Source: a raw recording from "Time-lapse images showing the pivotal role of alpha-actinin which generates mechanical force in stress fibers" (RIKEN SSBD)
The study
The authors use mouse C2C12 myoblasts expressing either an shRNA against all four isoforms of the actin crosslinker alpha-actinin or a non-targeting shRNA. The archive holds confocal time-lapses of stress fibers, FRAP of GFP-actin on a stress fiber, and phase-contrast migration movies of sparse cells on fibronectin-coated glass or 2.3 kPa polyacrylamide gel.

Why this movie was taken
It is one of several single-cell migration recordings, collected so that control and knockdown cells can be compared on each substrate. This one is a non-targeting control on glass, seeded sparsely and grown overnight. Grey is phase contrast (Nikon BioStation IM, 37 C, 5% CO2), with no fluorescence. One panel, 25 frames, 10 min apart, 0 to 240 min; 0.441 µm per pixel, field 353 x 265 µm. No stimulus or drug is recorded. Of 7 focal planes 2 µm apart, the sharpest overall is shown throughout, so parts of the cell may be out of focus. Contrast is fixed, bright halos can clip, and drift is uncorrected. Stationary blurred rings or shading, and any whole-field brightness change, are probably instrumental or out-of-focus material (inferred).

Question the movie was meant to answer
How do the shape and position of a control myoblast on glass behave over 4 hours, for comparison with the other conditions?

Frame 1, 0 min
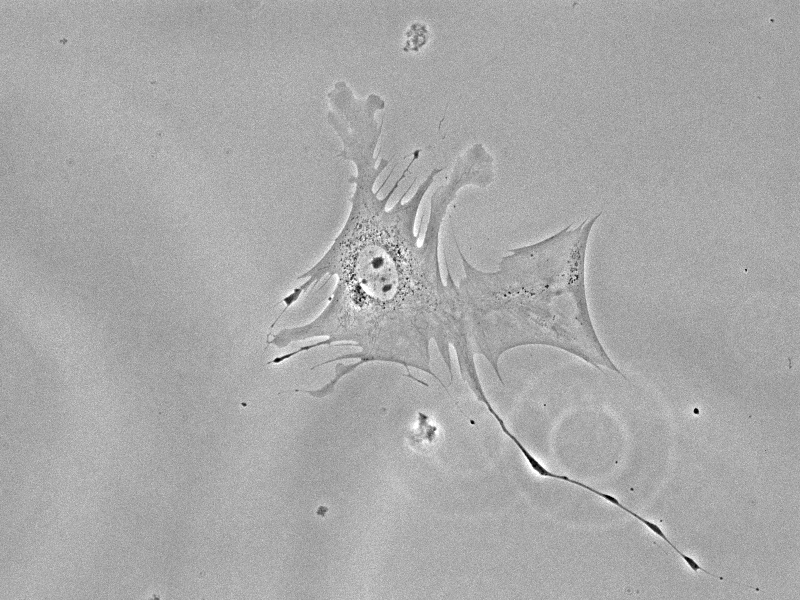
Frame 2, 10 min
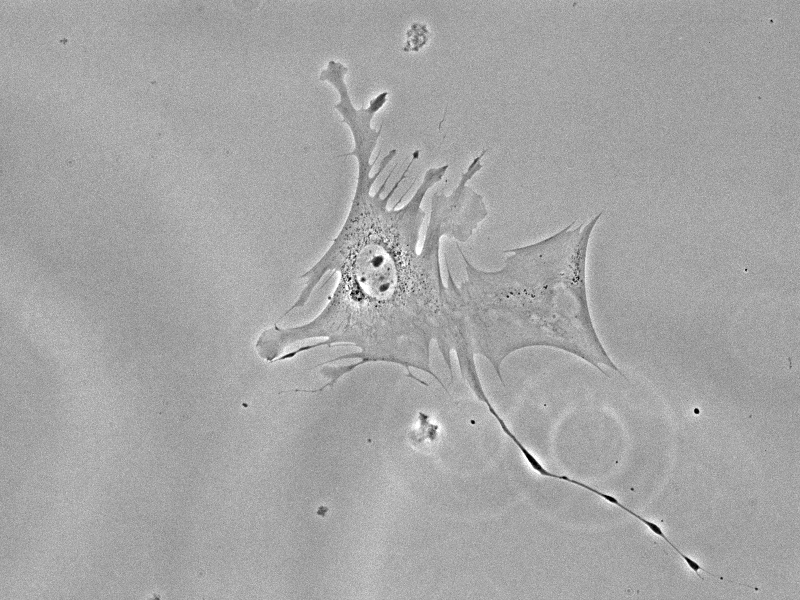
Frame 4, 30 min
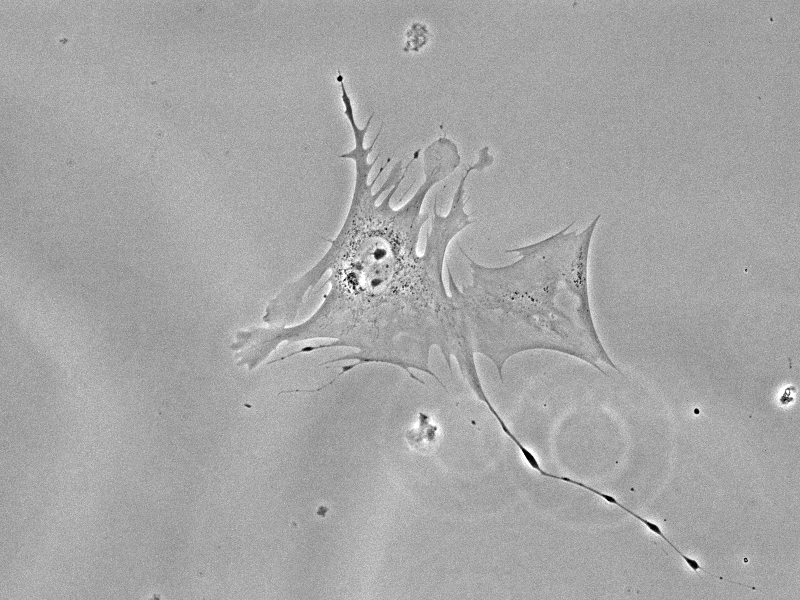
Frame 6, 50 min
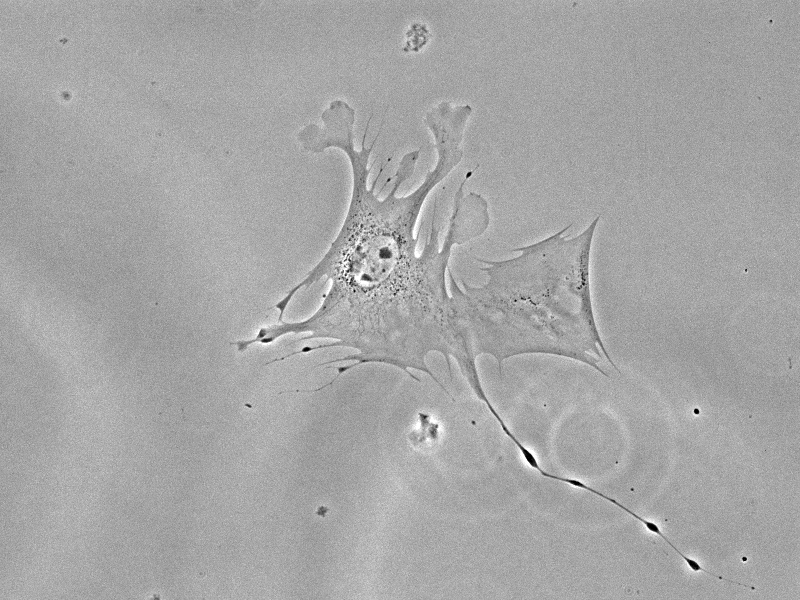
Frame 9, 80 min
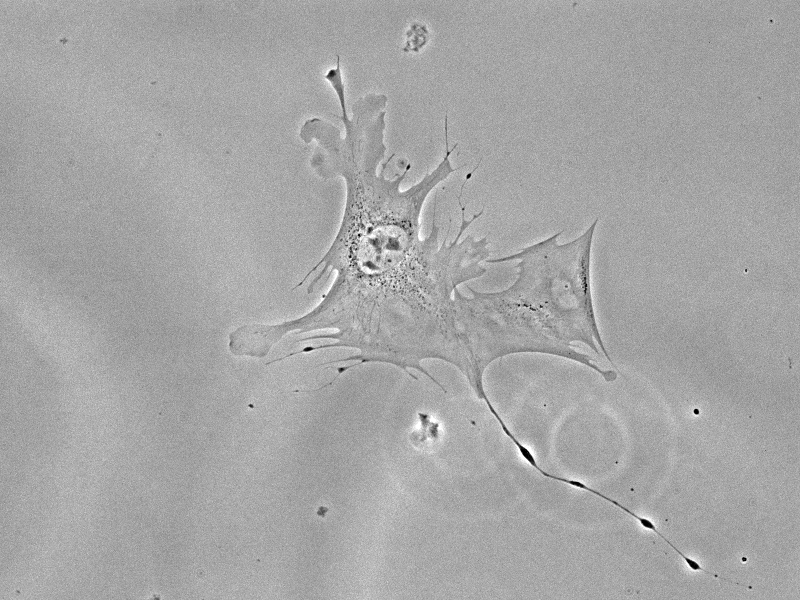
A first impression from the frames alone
Tail swellings pass through a fixed bend; the second parks about where the first began. The tail keeps one bend at nearly the same place on the glass. At 0 min the first swelling sits at or very near it. That swelling leaves toward the body and stops from about 130 min, while the second swelling travels inward and stops by 170-180 min close to the first one's starting point. A bend in a taut strand implies an attachment there (inference). The bend could be a fixed adhesion where mobile cytoplasm is held up, instead of the swellings simply running out of pull. Neither swelling enters the cell body, which simple retrieval of cytoplasm does not predict.

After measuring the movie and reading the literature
Tail blobs move in jumps past a bend
In one mouse muscle precursor cell, two blobs on the thin tail moved towards the body in jumps, and the second came to rest about where the first had started, but there is no good evidence that the bend in the tail is what stops them.

The test that would settle this finding, labelling or cutting the suspected attachment, cannot be made on these recordings, and the one indirect test available did not robustly favour it. What follows concerns one tail of one control myoblast and two swellings.

The movement is real. After removing sub-pixel drift, the first swelling travels 20 µm towards the body and stops from 130 min. The second travels 35 µm and stops from about 170 min. Its rest is 2.0 µm from the first one's initial centre, within its own 5.6 µm length. Both advance by large steps separated by pauses of 20 min or more. Neither entered the body within 240 min.

The bend is less fixed than described. For about 80 min it is a corner of about 35° at one place on the glass, even after the first swelling has moved off. From 90 min it relaxes, while the second swelling is still 14-16 µm away, and reaches 23° at 240 min; the vertex shifts about 3 µm. So swellings do not make the corner, and the tail is not held there rigidly throughout. A corner in a taut strand suggests lateral attachment, but that is inference.

Does the bend hold swellings up? One stop, at 120-140 min, lies right at it, and the final rest lies 4.3 µm beyond its original position. But the second swelling's 50-100 min stop is 15 µm away on a stretch without a detected kink, and the first swelling rests far from the corner. A broader idea, that swellings stop at small pre-existing nodes, gave 3, 2 and 1 of 4 stops within 2 µm at three detection thresholds; random placement does as well with probability 0.11, 0.24 and 0.62. Mean distance reached 0.037 at one threshold only. A third swelling creeps inward without clear stops. Both inner swellings move most near the bend just as it relaxes, which fits a shared change in tension or partial peeling, although the second one's largest step occurred with the bend unchanged. I favour that ordinary explanation, at about 45%.

None of five other movies repeats the event. Two hold loose analogues, one on a nearly straight strand and one at a branch; a third beaded tail shows none.

Drift cannot produce this travel. Choosing the sharpest plane may change apparent thickness, and 10-min sampling may hide motion within pauses.

The primary paper was not available; the record and the group's review passages do not mention it. Published work already shows retraction fibres anchored at discrete places and bulging under tension, with integrin spots tethering them. Faster imaging with integrin or interference reflection, over many tails, is needed before calling the bend a barrier.

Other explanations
1. The bend is an adhesion that holds up swellings (first reader's reading; about 25%). For: S2 stops 2.1 µm before the vertex at 120-140 min and rests just beyond; S1 began against it. Against: the 50-100 min stop is 15 µm away; S1's rest is not at the bend; the bend was already relaxing before S2 came; node test not above chance at most thresholds.

2. Pearling or fluid exchange sets spacing and stops; the match with the start point is chance (about 22%). For: S1-S2 spacing steady at 20.6-22.7 µm from 150 min, strand thins, swellings round up. Against: large unequal jumps.

3. S2 misidentified across the 12.9 µm step (about 4%). Against: similar darkness peak (611, then 594), no other candidate.

4. Swellings carry the bend with them (about 2%). Against: corner stays near (543,472) with S1 gone and S2 at least 14 µm away.

5. Drift, focus choice or other imaging artefact (about 2%). Debris is stable below 1 px. The display is the sharpest of 7 planes, which can alter halo and apparent thickness but not produce 20-35 µm travel. Ten-minute sampling could hide movements within a pause, and a jump may be a smooth glide.

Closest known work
PMC11900186 (opened, passages) is nearest: retraction fibres are anchored at tips and at discrete places, and tension makes bulges, preferably at three-way junctions. Same: swellings on spot-anchored strands under tension. Different: about 100 nm tubes, bulges forming in place, not micron-scale swellings travelling past an unbranched bend.

PMC5674152 (opened, passages): integrin puncta mark where migrasomes grow and tether the fibre; focal-adhesion markers absent. Different: growth in place. Paxillin, the proposed label, could miss such an attachment.

PMC9950420 (abstract only): tension-driven swelling, then tetraspanin-4 stabilisation.

PMC11347286 (opened, passages): source group's review; nothing on tails in the passages read.

Left as possibly new: travelling swellings stopping at attachments, which these data do not establish.

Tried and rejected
Wide-window debris tracking was noisy and discarded; tighter windows worked. Local-angle bend finding was biased by the swellings and failed in frames 24-25; replaced by fitted arms. Curvature peaks near x=658-660 in a check are tracing errors. The frame-13 straightness fit in the other control movie is unreliable.

Rejected: 'the bend is fixed throughout' (relaxes from 90 min); 'swellings stop only at bends' (S2 at 50-100 min). The wider claim in my first draft, that nodes in general are stations, is withdrawn after the randomisation test: hit counts p = 0.11, 0.24, 0.62 at three thresholds. S1's rest also lies at the end of the traced path, so its node match (0.5-1.0 µm) depends on threshold. Node detection and the 2 µm limit were chosen after seeing the tail. Literature searches returned no direct match, but cover titles and abstracts only.

